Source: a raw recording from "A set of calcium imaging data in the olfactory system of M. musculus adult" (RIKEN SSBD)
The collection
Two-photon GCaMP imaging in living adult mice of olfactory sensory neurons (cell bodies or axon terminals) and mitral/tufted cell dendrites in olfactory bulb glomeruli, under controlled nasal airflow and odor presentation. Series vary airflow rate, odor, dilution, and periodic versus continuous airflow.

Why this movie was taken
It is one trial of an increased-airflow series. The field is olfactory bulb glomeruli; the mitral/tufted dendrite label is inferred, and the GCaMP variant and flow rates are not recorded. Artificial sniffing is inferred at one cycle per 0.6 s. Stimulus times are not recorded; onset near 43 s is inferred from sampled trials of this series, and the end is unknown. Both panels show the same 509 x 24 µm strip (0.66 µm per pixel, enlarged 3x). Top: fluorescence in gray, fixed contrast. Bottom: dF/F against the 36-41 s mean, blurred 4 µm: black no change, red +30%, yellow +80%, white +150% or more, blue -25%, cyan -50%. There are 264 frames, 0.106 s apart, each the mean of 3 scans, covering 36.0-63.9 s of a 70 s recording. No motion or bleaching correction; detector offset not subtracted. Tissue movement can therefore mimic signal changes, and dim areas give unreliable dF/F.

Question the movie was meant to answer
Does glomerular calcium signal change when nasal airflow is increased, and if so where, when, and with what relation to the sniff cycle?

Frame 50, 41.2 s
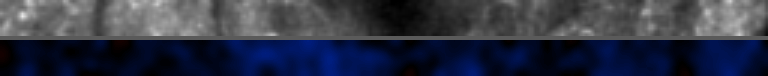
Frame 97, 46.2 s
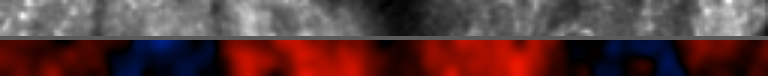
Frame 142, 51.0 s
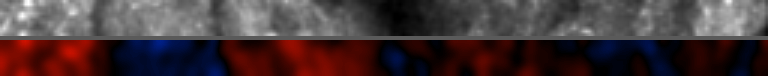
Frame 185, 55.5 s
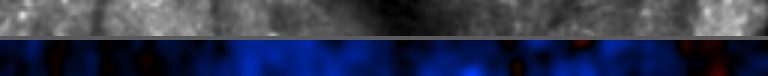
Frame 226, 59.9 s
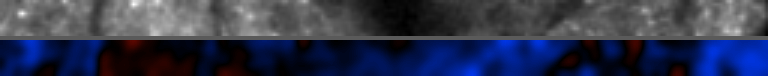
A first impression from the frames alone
One glomerulus is silent during the response, then gives its strongest sniff pulses when its neighbours fall silent. In the frames this glomerulus stays at or slightly below baseline (2-4% low) from 43.1 to about 52 s while both neighbours rise strongly. Its pulses nearly vanish at the onset. From 55.8 s it rises to 9-13% with borders at both seams while its neighbours sink below baseline, then fades over several seconds. Released lateral or presynaptic inhibition would produce this, as would a flow-decrease (OFF-type) receptor input or rebound excitability. Known work finds strong interglomerular inhibition sparse [PMC6367436], so an opposed neighbour would be notable. The main rival is a focus shift: new bright points appear in this glomerulus by 55.8 s.

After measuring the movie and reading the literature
One smell-map unit answers airflow backwards
In a single mouse recording, one of six units of the brain's smell map nearly stopped pulsing with each artificial sniff when the others brightened, at an inferred rise in nasal airflow, and then pulsed about twice as strongly as normal for roughly two seconds, and stayed brighter for about four, after the others dropped.

Each glomerulus pools input from one receptor type. Here five of six regions brighten near 43 s, when airflow is inferred to step up, and fall after about 55 s, inferred to be the return. One, B, does the opposite. No repeat trial, flow record or sensory-axon image was available, so cause and repeatability are untested.

The firm evidence is the sniff rhythm. B's pulse is 2.7-3.9% in baseline and 1.0±0.2% at 43.3-45.1 s, while A and D pulse two to three times harder. It recovers slowly, then reaches 6.3±0.4% at 55.5-57.9 s. Six of 7 cycles after the drop exceed the largest of 11 baseline cycles, and 3 of 4 onset cycles lie below the smallest. The effect is in 4 of 4 sub-blocks of B, but the clear excess is one 3-cycle window. The mean rises 6-9% for about 4 s.

Several results narrow the first reading. The mean dip shrinks to about -1% once drift is regressed out, so only loss of pulses shows suppression. The pulse was already 2.3% just before onset. C and E keep pulsing after the drop. B has one large cycle at 54.3 s, before the neighbours fall.

Could processing have made it? Drift of up to 0.5 px is real, but B returns to about +1% with drift at its maximum, and the rise survives registration and drift regression. There are no repeated frames. Averaging three scans leaves about 5.6 frames per sniff, enough for pulse size but coarse for phase. Percentages depend on the 36-41 s baseline, the unknown black level and detector offset; pulse ratios within B do not depend on the offset. The excerpt omits the first 36 s, so a slow trend before it cannot be checked. The narrow strip omits most neighbours that might inhibit B.

Release from lateral inhibition fits the opposed courses, but two shared steps create such a correlation anyway; with slow trends removed it is -0.40 (p=0.08) and -0.25 (p=0.41). Reduced sensory drive is a serious rival (PMC8059884), and strong lateral inhibition comes from about 5% of tested spots (PMC6367436).

The nearest paper opened, PMC3578271, found 11% inhibited and 2% OFF among 91 odor-responding glomerular regions, with rebound in 4 of 7 inhibited neurons. What is left as new is the airflow stimulus and the sniff-resolved overshoot, in one glomerulus. The probable source paper could not be read and may plot it.

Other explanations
1) Sensory input to B falls with higher flow and rebounds on return (receptor-level suppression, airborne traces, adaptation). About 30%. For: PMC8059884 found mitral/tufted suppression nearly always with reduced glutamate drive (odors). Neither supported nor excluded here: input was not imaged.

2) Inhibition within the glomerulus or on its own axon terminals, then recovery or intrinsic rebound. About 15%. For: recovery begins during the response. Against: no brief onset transient at 0.106 s resolution, whereas E shows one (+51%).

3) Spontaneous state or blood-flow change coinciding with the steps. About 8%. Against: timing at both transitions and kept sniff phase. One trial cannot exclude it.

4) Focus or tissue shift. About 5% for the pulses and the late rise. For: drift accelerates from about 55.5 s; some bright points persist to 64 s. Against: B returns to about +1% with drift at its maximum; the rise survives registration and drift regression. Drift could account for most of the small mean dip.

5) Scattered light from neighbours. Under 3%: wrong sign for the late rise. At onset it would add pulses to B, not remove them, unless the phases cancelled; A's onset phase (124 degrees) is close to B's, so cancellation by A is unlikely.

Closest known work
NEAREST: PMC3578271 (opened at passages). Two-photon odor imaging around glomeruli; of 91 responding glomerular regions 87% ON, 11% INHIBITED, 2% OFF; 4 of 7 inhibited neurons rebounded above prestimulus firing when odor ended. Same: inhibited glomerular responses, rebound. Differs: odor not airflow; rebound shown in single-neuron spiking; no sniff-by-sniff pulse size. Left as new: only the stimulus (airflow step, no odor recorded) and the sniff-resolved loss and overshoot, in one glomerulus.

PMC3027679 (opened): rat mitral/tufted units without odor; 50% and 55.6% of activity patterns changed with lower and higher flow. No imaging; no step-off rebound in the passages read.

PMC8059884 (opened at passages): suppressive mitral/tufted calcium 1.8% of glomerulus-odor pairs anesthetized, 21% awake, nearly always with reduced glutamate. Odors.

PMC6367436 (opened at passages): 5.3±8.6% of optogenetic spots inhibit a given cell.

PMC6397952 (opened at passages): some mitral/tufted cells respond to odor increments or decrements, likened to ON/OFF. Concentration at constant total airflow.

PMC13116878 (opened): basal glomerular activity partly airflow-driven, so graded decreases are possible.

PMC8691435 (abstract only): clean-air pulses give complex glomerular patterns in honey bee.

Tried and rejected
- Focus or drift as the cause of the late rise: rejected by registration, drift regression, and B's return to baseline at maximal drift.
- Bright points as the only source: rejected, 94% of pixels rise and the pulses remain without the spot.
- Repeated frames: none.
- Change of sniff rate in B: none, about 1.66-1.69 Hz.
- A true fall of the mean: not established.
- Cycle-by-cycle antagonism independent of slow trends: not significant.
- First registration attempt failed on a software argument, replaced in a check.
- No readable copy of the probable source paper.

